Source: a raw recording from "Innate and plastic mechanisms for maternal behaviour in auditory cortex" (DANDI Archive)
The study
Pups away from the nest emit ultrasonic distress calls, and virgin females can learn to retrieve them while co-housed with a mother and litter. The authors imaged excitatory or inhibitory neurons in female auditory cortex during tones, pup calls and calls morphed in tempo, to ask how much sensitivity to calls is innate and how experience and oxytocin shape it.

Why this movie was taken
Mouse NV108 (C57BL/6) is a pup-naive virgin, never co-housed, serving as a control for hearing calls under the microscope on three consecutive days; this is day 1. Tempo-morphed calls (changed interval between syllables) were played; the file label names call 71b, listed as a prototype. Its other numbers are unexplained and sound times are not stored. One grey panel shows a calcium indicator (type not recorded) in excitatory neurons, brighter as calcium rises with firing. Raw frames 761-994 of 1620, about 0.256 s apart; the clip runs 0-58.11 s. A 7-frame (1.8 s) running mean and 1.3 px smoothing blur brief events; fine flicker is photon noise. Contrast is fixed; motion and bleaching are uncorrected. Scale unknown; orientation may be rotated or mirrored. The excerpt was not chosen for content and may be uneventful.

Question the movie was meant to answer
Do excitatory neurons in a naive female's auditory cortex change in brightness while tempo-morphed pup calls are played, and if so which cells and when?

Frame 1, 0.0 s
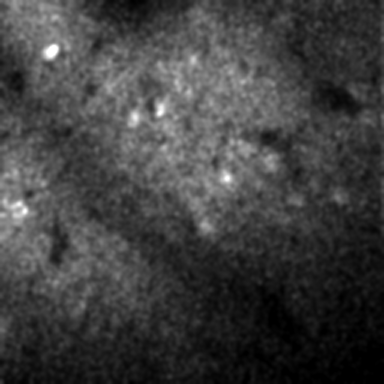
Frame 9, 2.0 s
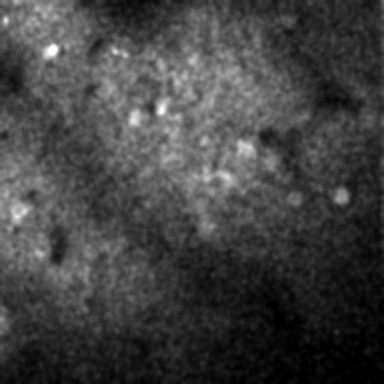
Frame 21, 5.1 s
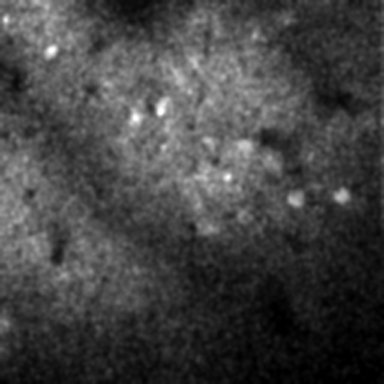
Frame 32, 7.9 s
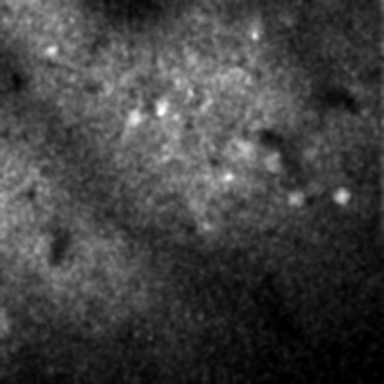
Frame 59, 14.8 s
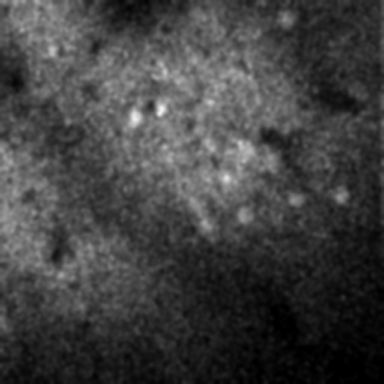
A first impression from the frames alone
Many of the larger rises bunch at intervals of roughly ten seconds. Seen: the ring-like cell peaks near 0.8, 10.5, about 20 (weak), 31 and 41 s. The outer isolated cell peaks near 10, 20, 30, 41 (weak) and 50.7 s. The far-corner cell peaks near 11.5 s, the far-margin neuron near 21 s and the patch neuron near 42 s, and several cells rise at 50-53 s. Clear exceptions include the corner neuron's step at 35 s, the edge cell at 37 s, the cell beside the vessel-like gap at 16 s and the cell below the patch at 15 s. Inference: a sound repeated at a fixed interval, with different cells answering on different trials, would give this. A slow arousal rhythm or chance selection of peaks would too. Naming the period after looking at the peaks makes chance a serious rival.

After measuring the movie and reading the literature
Ten-second rhythm fades when all cells count
A few brain cells in this mouse's hearing cortex do brighten about every ten seconds, but across all the active cells measured in this one-minute clip the rhythm is no clearer than selection by eye would give, and the same cells do not keep it in a second recording of the same field.

The tests that would settle this, alignment to sound times and the full recording, cannot be run: sound times are not stored and only frames 761-994 are supplied. What follows concerns one 58 s clip from one mouse.

The individual rises are real. Drift is at most 0.2 px, saturation negligible and no frames repeat. The ring-like cell peaks at 0.8, 10.5, 19.7, 31.0 and 41.2 s, and the isolated cell near most of the same times. Yet only 21 of 44 rises in 16 cells lie within 1.5 s of the reader's times, against about 13 expected, and those times came from the same peaks. Five sites peak at 27.9-28.7 s and five at 36-37.5 s.

Across 29 automatically found cells, alignment to 10.24 s is 0.15, p=0.55, and p is 0.21-0.51 at four peak thresholds. Population autocorrelation there is within the shuffled range. Five cells chosen from shifted data, matched for events and held to this period, look as rhythmic as the reader's five in 91% of runs.

Some results go the other way. The hand-placed cells reach p=0.027, falling to 0.38 without ring, ring2 and the isolated cell. A period of 11-12 s is nominally above chance, p=0.009-0.046, but spans about five cycles. Onsets of five cells chosen afterwards sit near multiples of 40 raw frames, R 0.70; allowing for the choice, chance does as well in 49% of runs, and only 5 of 27 onsets in the remaining cells fall there, 6 expected.

The same cells in a second recording of that field (mean images correlate 0.96) show R 0.18, p=0.39, and 0 of 5 other movies locks at ten seconds. The test finds half-locked simulated events in 93% of runs but 30%-locked in only 45%. Its real positive case, tones in another mouse, weakens to p=0.04-0.05 when synchronous events are merged.

Processing: the 1.8 s running mean blurs timing and could hide locking faster than that, but noise passed through it gives no excess at 40 frames. Projection is not involved. Excerpting matters: six cycles can resemble a rhythm by chance.

I favour selection among sparse rises (about 70%), over a slow network fluctuation (15%) or a ten-second stimulus (10%). Whether any cell answers calls is untested. The paper could not be opened. That repeats of a sound recruit different cells is already described (PMC12685297), so nothing supported here is new.

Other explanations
1. Sound about every 10.24 s, different cells on different trials (about 10%). For: in 5 cells chosen afterwards (ring, ring2, far-corner, far-margin, patch) onsets cluster near multiples of 40 raw frames, R 0.70, n=12, uncorrected p=0.0006; lengths 1620 and 1220 equal 40x40+20 and 30x40+20 (arithmetic, not a log). Against: correcting for choosing 5 of 16 cells gives 0.49 at this period and 0.95 at any; outside these cells 5 of 27 onsets are within 4 frames of a multiple, 6 expected; fails in other6.

2. Slow arousal or network rhythm of 11-12 s (about 15%). For: best period 11-12 s in both cell sets; field-mean bumps near 3-6, 28, 43 and 52 s with a broad maximum near 12 s. Against: about five cycles; population variance not above shuffled (p=0.11); not shared. Joint activity itself was nominally above chance elsewhere (other6 p=0.051, NV84 p=0.006), which favours loose co-activation, not a period. No pupil or running record.

3. Faster stimulus lattice, 2.56 or 5.12 s (about 4%). Here p=0.44-0.56 and 0.27-0.32, automatic set.

4. Motion, bleaching, repeated frames or the running mean (about 1%). Checks count against it.

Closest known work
Nearest opened: PMC12685297, two-photon imaging in mouse auditory cortex; states that repeats of one sound recruit differing ensembles. Same: different cells on different repeats. Differs: known tone times, no pup calls, no ten-second rhythm. Left as new: nothing supported.
PMC2214813 (opened): awake rat auditory cortex, under 5% of neurons strongly active at an instant. Same: sparseness. Differs: electrodes, known stimuli.
PMC5830453 (opened): patch recordings of spontaneous and call-evoked firing in mouse auditory cortex; 1 s intervals.
PMC8387235 (opened): pup-call playback with tetrodes and photometry; passages read give no ten-second interval.
PMC13321355 (opened): pup-call responses across the brain; passages read do not address timing.
PMC8853659 (opened, a check, search words not found; abstract): pupil and population coupling, a lead only.

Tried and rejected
- My first selection test let shuffled data choose any period and cells with few events, too harsh on the finding; replaced by the event-matched, fixed-period test.
- 40-frame onset lattice, p=0.0006 uncorrected: 0.49 after cell selection.
- 10-frame (2.56 s) lattice suggested by a check: p=0.44-0.56 here. Low elsewhere: other6 0.012 and 0.051, other5 0.024 and 0.050, but 0.097 or more after merging synchronous events.
- 20-frame period: low in other5, also other2 (p<0.001 at one threshold, 0.118 at the other), other3 0.046 and other4 0.049; only other5 stays near 0.05 after merging.
- Scan periods elsewhere: other2 11 p=0.02 (22.5 frames), other3 0.015-0.025 near 6.8 s, other5 0.002-0.035 near 6.2 s at low thresholds; none at ten seconds.
- Whole-recording test: only frames 761-994 supplied.

